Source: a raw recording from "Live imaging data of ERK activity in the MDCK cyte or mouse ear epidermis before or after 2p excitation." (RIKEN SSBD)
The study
The deposit concerns 2paRAF, a light-activated RAF1 construct switched on by two-photon excitation, with ERK activity followed by FRET. Here the ear epidermis of a living mouse is filmed; expression of 2paRAF and of a nuclear ERK FRET sensor is inferred from the rest of the deposit.

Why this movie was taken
It is the baseline recorded before two-photon photoactivation of a single cell. It contains no stimulus, and which cell was later targeted is unknown. Left panel: sensor brightness in grey (CFP + FRET, gamma 0.7). Right panel: same field, hue gives the FRET/CFP ratio (higher means more ERK activity), from blue (0.88 or less) through cyan, green (1.15) and yellow to red (1.42 or more); brightness follows intensity and saturated pixels are grey. CFP and FRET channel identity is inferred. Two-photon imaging at 880 nm, one plane, 21 frames, 3 min apart, 0 to 60 min; 0.397 µm/pixel, each panel 203 µm wide. Images are offset-subtracted and smoothed, with fixed contrast and no registration, so tissue drift or focus change is not corrected. Hue outside nuclei, including the large bright unidentified structure at the left edge, is not a reliable ERK readout.

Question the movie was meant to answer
What is ERK activity in individual epidermal nuclei before photoactivation, and does it vary between cells or over time?

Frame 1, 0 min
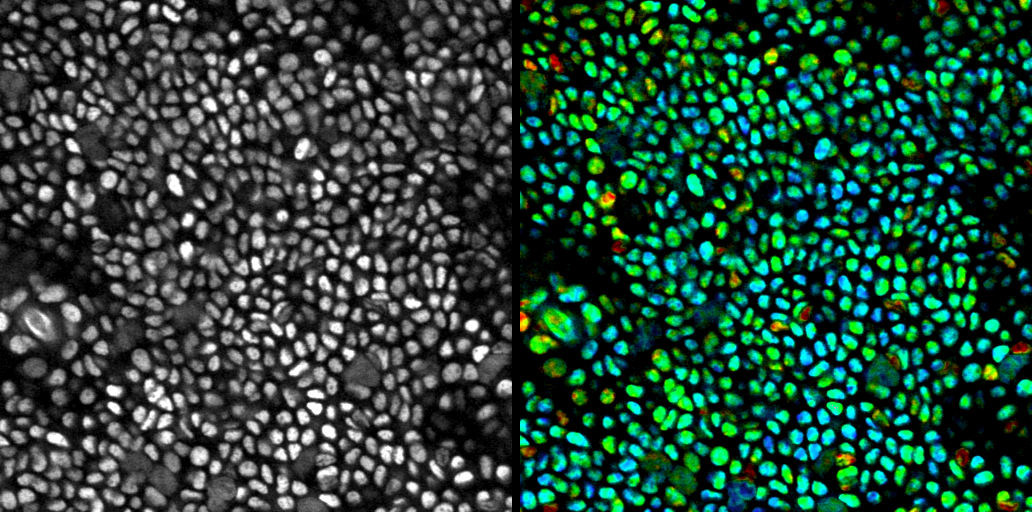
This is a living sheet of ear keratinocytes, their nuclei marked by an ERK FRET sensor. The close packing of small oval nuclei suggests an optical plane mostly at or near the basal, proliferative layer. A few nuclei are larger, rounder and fainter; they may be late in the cell cycle or belong to differentiating cells just above. Several broader, dimmer bodies, about twice a nucleus in width, look like cells whose sensor fills the cytoplasm, as expected once the nuclear envelope is gone in mitosis; one frame cannot confirm it. In these cells, growth factor receptors normally act through RAS to turn on RAF, which phosphorylates MEK, and MEK phosphorylates ERK. Active ERK then modifies the sensor's substrate, folding the sensor so that the FRET/CFP ratio rises. Light-activated RAF1 would enter this cascade below the receptors, so one cell could later be switched on and its neighbours watched, but nothing is stimulated here.

At rest, most nuclei have low to intermediate ratios, and neighbours often differ, so basal ERK activity appears to be set partly cell by cell. The few high-ratio nuclei are scattered, and no radial patch resembles the spreading ERK bursts known from other work in mouse skin (PMC4337632). Many of them are dim or partial, so noise, autofluorescence or another cell type could raise their ratio. The large bright body at the left edge, ringed by nuclei, is possibly a hair follicle, but its ratio says nothing reliable about ERK. One frame cannot separate stable differences from pulses.

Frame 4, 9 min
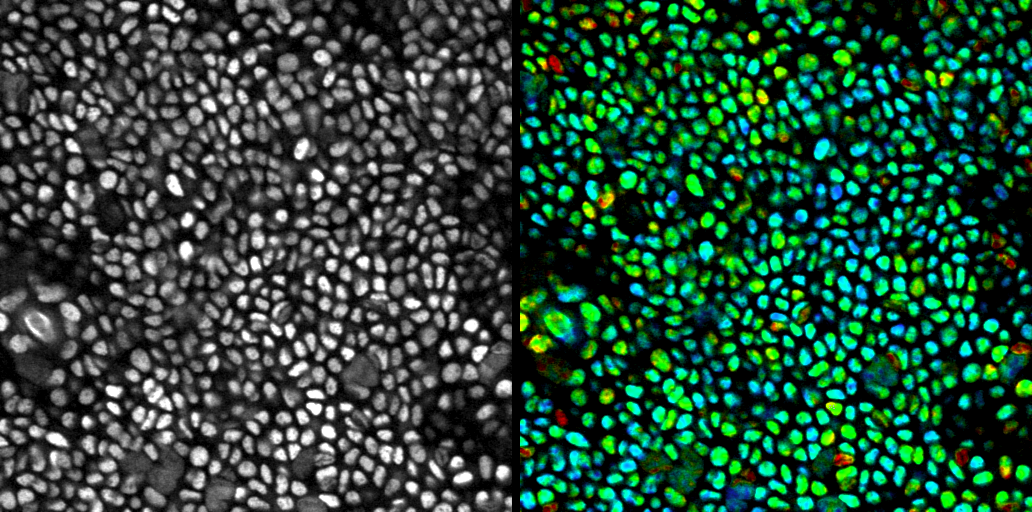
Most keratinocytes hold low to intermediate basal ERK activity over these nine minutes, and many neighbours stay different from each other, so at least part of the cell-to-cell variation lasts several minutes. Small ratio shifts that reverse between frames are no larger than noise.

One nucleus bordering the possible follicle departs from this: its ratio is high at 3 and 6 min and partly down by 9 min, while no ring of neighbours follows. This may be a brief, cell-autonomous ERK pulse, although a small focus change could mimic it.

The basal layer is also dividing. Just below that nucleus, a round nucleus is replaced between 3 and 6 min by a broader, dimmer body that persists, and a nucleus near the lower edge does the same beside a body already pale; the sensor has probably spilled into the cytoplasm as the envelope broke down. The reverse happens well above the follicle, where a pale body present at 0 min gathers its sensor into two parallel bands by 6–9 min, as expected if two daughter nuclei are re-forming and importing it again. That favours mitosis over terminal differentiation for the pale bodies as a class. Their ratio is not a reliable ERK readout.

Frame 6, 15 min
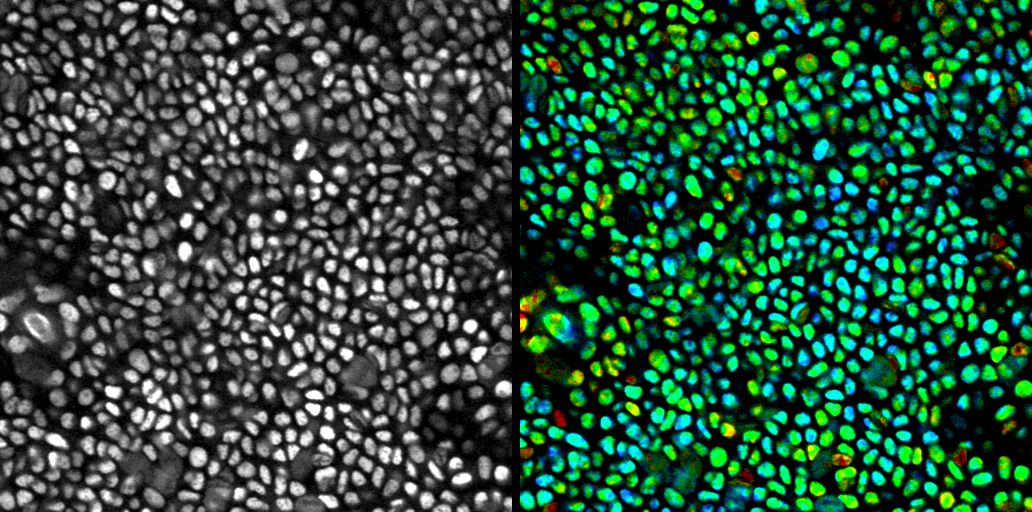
Baseline ERK activity is not fixed in every keratinocyte: most nuclei keep their low to intermediate ratios from 9 to 15 min, but a few near the possible follicle shift over successive frames. The nucleus cut by the field edge climbs back by 12 min to the high ratio it had at 0 min, the one just above it is high too, and both stay so at 15 min, while the nucleus that pulsed earlier, just below them, settles further. Several nuclei below and to the right of the follicle also rise modestly by 15 min.

This staggered timing could reflect separate pulses or weak local signalling; in other work on mouse skin, shed EGFR ligands spread ERK activity between cells (PMC4337632). No continuous outward front is visible, and small focus changes could contribute, especially in partial nuclei.

Meanwhile cells finish dividing. The two bands above the follicle sharpen into separate, small nuclei by 15 min with a dark gap between them, and a pale body at the far edge of the sheet from the follicle likewise gathers two bright, compact nuclei at its ends between 9 and 15 min. Each pair probably marks daughters whose new envelopes are re-importing the sensor. The pale body below the follicle stays single.

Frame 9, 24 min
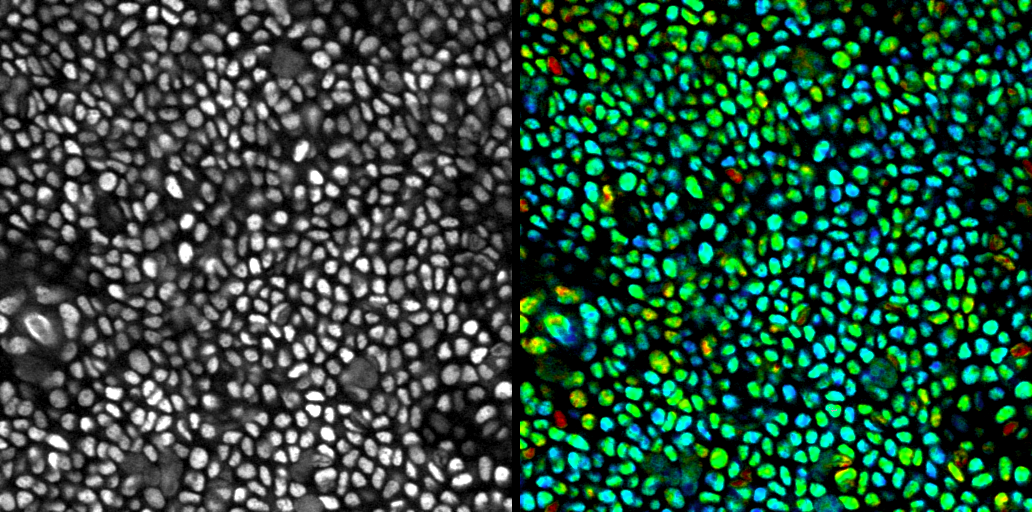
Basal ERK activity keeps rising and falling at different times in different cells near the possible follicle. Several nuclei just below it, raised at 15 min, fall toward the resting level by 24 min, while nuclei a few cells farther to the right rise; a small group peaks around 21 min. A larger round nucleus between them and the pale body, already above most of its neighbours, edges a little higher by 24 min with similar brightness and shape. Weak ligand-mediated spread outward is possible, but the rises are patchy and no continuous front is resolved, so independent pulses remain an alternative. Across the rest of the sheet, low to intermediate ratios persist.

Near the top, a large round nucleus swells slightly and gives way between 15 and 18 min to a broader, dimmer body that persists, repeating the earlier event. Its size fits a G2 cell losing its nuclear envelope at mitotic entry, and the paired nuclei that have already emerged from other pale bodies support that reading, although this cell has not yet divided. The resulting ratio change there should not be read as ERK.

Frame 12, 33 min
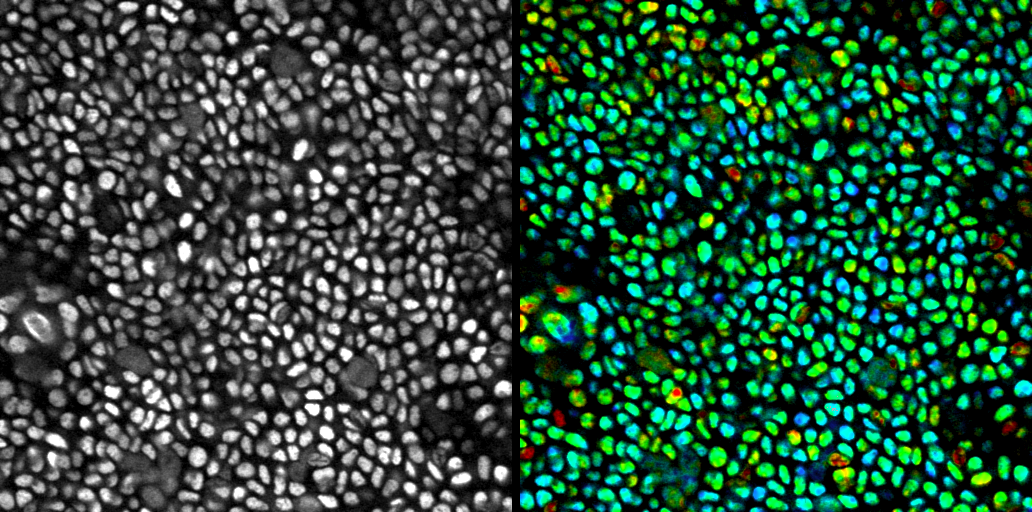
Two more large, round keratinocytes lose their compact nuclei between 30 and 33 min, one to the right of the pale body below the possible follicle, the other in the upper part of the sheet. Each becomes a broader, dimmer body as its sensor spreads into the cytoplasm, and a third large nucleus, near the lower edge, is dimming by 33 min. All three swell slightly and their ratios end higher just before that step, as expected of G2 cells entering mitosis. In other work, ERK bursts in mouse skin promote passage through G2/M (PMC4337632), and CDK1 can also phosphorylate ERK sensors of the EKAREV type (PMC7615346), so the rise need not be ERK. The first nucleus is the large one noted at 24 min; its raised ratio may therefore be tied to mitotic entry rather than to a ligand response.

Elsewhere, a bright oval nucleus near mid-sheet climbs from a low ratio at 27 min to a high one at 33 min without its neighbours, probably a cell-autonomous ERK pulse. Scattered nuclei elsewhere in the sheet also rise by 33 min, but one time point cannot separate spreading ERK activity from a focus change.

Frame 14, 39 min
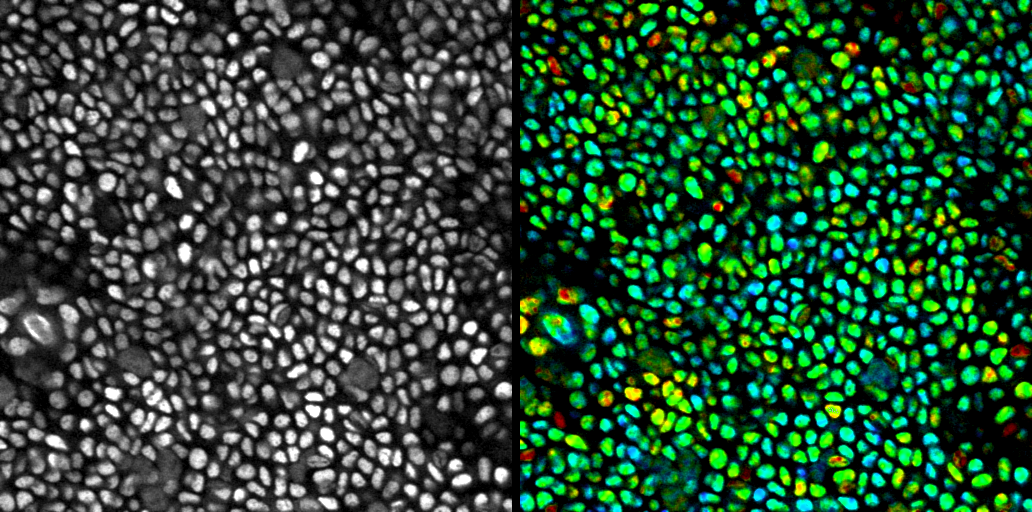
Below the pale bodies near the possible follicle, a compact group of keratinocytes now raises ERK activity together. One nucleus, already rising at 30 min, is very high at 33 min while most neighbours are low to intermediate; it eases by 36 min as adjacent nuclei begin to rise, and by 39 min about nine are high. This is the closest thing so far to a spreading ERK burst, in which an active cell sheds EGFR ligands that activate its neighbours. The first nucleus leads the group by several minutes and may be the source, but no outward ring is resolved.

The oval mid-sheet nucleus falls back without a neighbour wave, supporting a brief cell-autonomous pulse. Beyond both, ratios rise modestly across every part of the sheet: nuclei with clearly raised ratios grow from about 7% at 33 min to 13% at 39 min, including bright, whole nuclei whose brightness barely changes. So broad a shift could be systemic or optical, but one long-standing pale body shifts the opposite way, which argues against a uniform optical change.

The dimming nucleus near the lower edge becomes a full pale body by 36 min. Beside it, two small bright spots become compact within the older pale area, probably daughter nuclei re-forming; the body below the follicle remains undivided.

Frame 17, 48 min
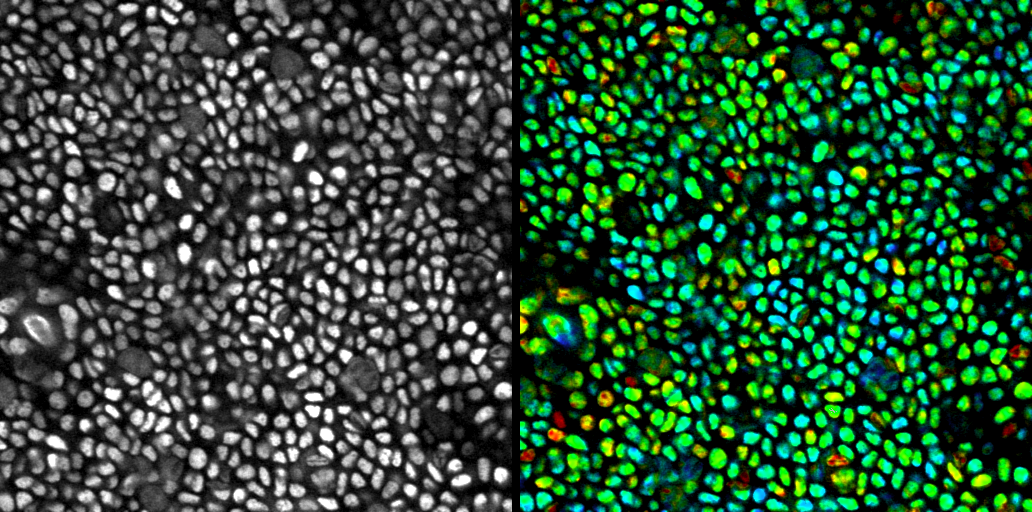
The small group of keratinocytes below the pale body near the possible follicle completes a local ERK burst. Their ratios peak around 42 min, fall unevenly at 45 min and are mostly near the surrounding level by 48 min, as expected when ligand input fades and phosphatases reset the cascade. Some nuclei between the group and the follicle rise a little by 45 min, so weak spread through shed EGFR ligands remains plausible, but no clear front forms. Farther into the sheet, one oval nucleus climbs by 42 min and eases only slightly by 48 min while its close neighbours stay low, probably a cell-autonomous pulse. The modest rise shared by the whole sheet crests at 42–45 min.

A pale body far to the right of the follicle, single since 0 min, now divides: two dark patches, probably chromosomes excluding the sensor, lie at opposite sides by 42 min, a notch cuts in by 45 min, and two lobes stand out by 48 min. Its ratio has dropped below that of the younger pale bodies, perhaps because CDK1 is switched off at anaphase and the sensor loses phosphate. The oldest body followed from envelope loss shows the same drop and loses its smooth outline. Near the top, another nucleus gives way to a pale body by 42 min.

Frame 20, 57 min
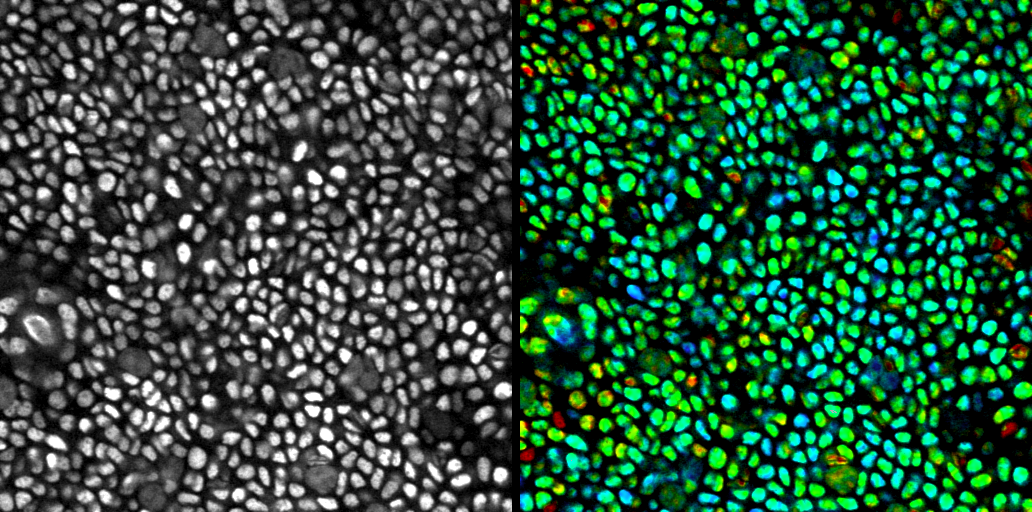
Most keratinocytes drift back toward low basal ERK activity as scattered pulses end without new ones of similar extent replacing them. The oval nucleus that had peaked around 42 min drops by 51 min and stays down, its close neighbours never having followed, which supports a cell-autonomous pulse ended by phosphatases. The shared rise also eases across the sheet, including bright, whole nuclei, whether its cause was systemic or optical.

A few cells still fire: a nucleus above the possible follicle peaks by 54 min and then eases, and a few small nuclei to the right of the follicle are high at 54 min and partly fall by 57 min, without a spreading front.

Mitoses move forward in several cells. The dividing body far from the follicle holds two separating lobes. The oldest body below the follicle has split into two dim patches by 54 min, about 50 min after it lost its envelope. Near the top, the body formed at 18 min shows dark inner patches by 54 min and a cleft by 57 min, its ratio now low, so it too appears to be dividing about 40 min after envelope loss. Near the bottom of the sheet, a large nucleus with a slightly raised ratio gives way to a broader, dimmer body between 48 and 51 min.

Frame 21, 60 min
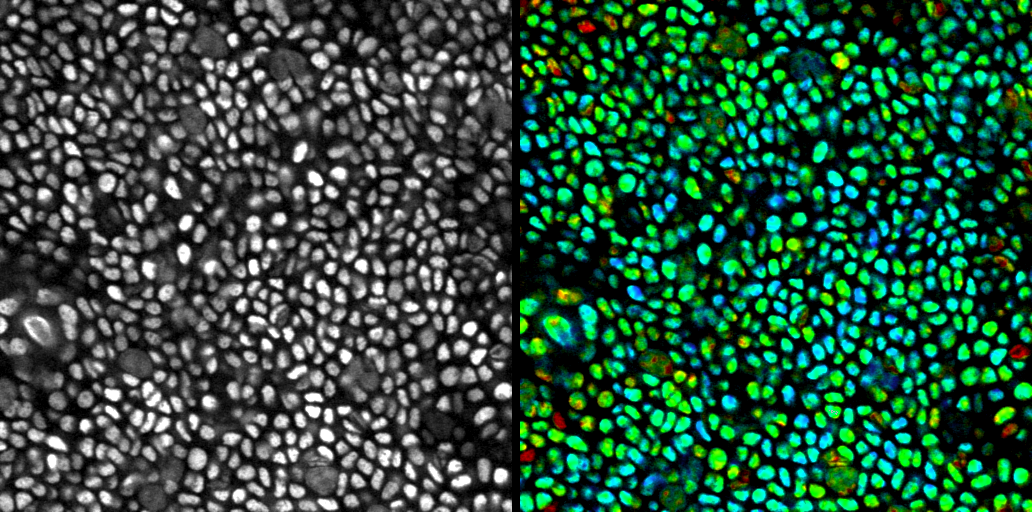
ERK activity returns to its low to intermediate baseline in most keratinocytes, and no new burst opens in the last three minutes. In mid-sheet, two neighbouring round nuclei are slightly higher than at 57 min, but the change is no larger than noise and one of them was nearly as high at 54 min, so it is not evidence of a new pulse.

Over the hour, the unstimulated epidermis holds lasting cell-to-cell differences, brief solitary pulses, one local group burst and one modest rise shared by the sheet. A later response to activated RAF1 would therefore have to stand out from spontaneous activity, in timing and in its centring on the targeted cell.

The tissue is also proliferating. The body near the top is now almost cut into two lobes, about 42 min after its envelope broke down, while the bodies formed at 33 min or later remain single. Such slow mitosis is not unusual in living skin: in one mouse back-skin cell, prometaphase to early anaphase took about 80 min (PMC5033459). The pale bodies are therefore best read as mitotic cells at different stages, though without a DNA label each unfinished one remains a probable case.

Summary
In ear keratinocytes, growth factor receptors act through RAS, RAF and MEK to activate ERK, which modifies the nuclear sensor and raises its FRET/CFP ratio; phosphatases end each episode. Through the hour most nuclei held low to intermediate ratios, with lasting differences between neighbours. Activity near the possible follicle shifted asynchronously from 3 to 24 min. One mid-sheet nucleus rose alone by 33 min and fell by 39 min; another peaked around 42 min and dropped by 51 min. Below the pale bodies near the follicle, one nucleus rose from 30 min and was very high at 33 min, about nine were high by 39 min, and the group peaked around 42 min and mostly recovered by 48 min, probably through shed EGFR ligands. The whole sheet rose modestly from 33–36 min, crested at 42–45 min and eased by 60 min, perhaps systemically. Meanwhile at least eight large nuclei gave way to broad, dim bodies as their envelopes broke down, and several pale bodies split in two or yielded paired small nuclei: the basal layer was dividing.

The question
Partly answered. Unstimulated ERK activity is mostly low to intermediate. It varies between cells, and part of that variation lasts: ratios of about 600 nuclei followed throughout still correlate at 0 and 60 min (r about 0.5). It varies over time, as the mid-sheet pulse (27–39 min) and the group burst (30–48 min) show best. Bright nuclei that keep their shape make noise an unlikely explanation for the clearest pulses. The ratios are relative: without ERK or MEK inhibition, they give neither a zero level nor proof of ERK specificity. One unregistered plane cannot exclude focus effects, and 3 min sampling may miss a spreading front. The targeted cell is unknown, so its own baseline cannot be given.

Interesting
First, the ratio appears to follow mitosis. Several large nuclei ended slightly high before envelope loss, the pale bodies stayed near 1.15–1.2, and those that divided dropped toward 1.0 around the time two dark patches or a cleft appeared, even as interphase nuclei rose. This fits CDK1 phosphorylating the sensor until anaphase (EKAREV is known to be sensitive to it, PMC7615346), with or without G2 ERK activity. Confidence is high for division in the clearest cells and moderate for CDK1, since ratios outside nuclei are poor ERK readouts. A histone reporter, z-stacks and MEK or CDK1 inhibitors would test this.

Second, the group burst may begin in one cell that activates its neighbours. It lies about 50 µm from the follicle, where such bursts are enriched, but is smaller and briefer than the published ones, which reach a radius near 48 µm and last about 30 min (PMC4337632). Confidence is moderate for the burst, low for the source. Faster imaging with EGFR or ADAM17 inhibition would test it.

Third, a few small, dim bodies keep very high ratios in most frames, unlike pulsing keratinocytes. They may be autofluorescent, dying or immune cells; confidence is low. Sensor-negative skin and Langerin, CD3 and caspase staining would distinguish these.

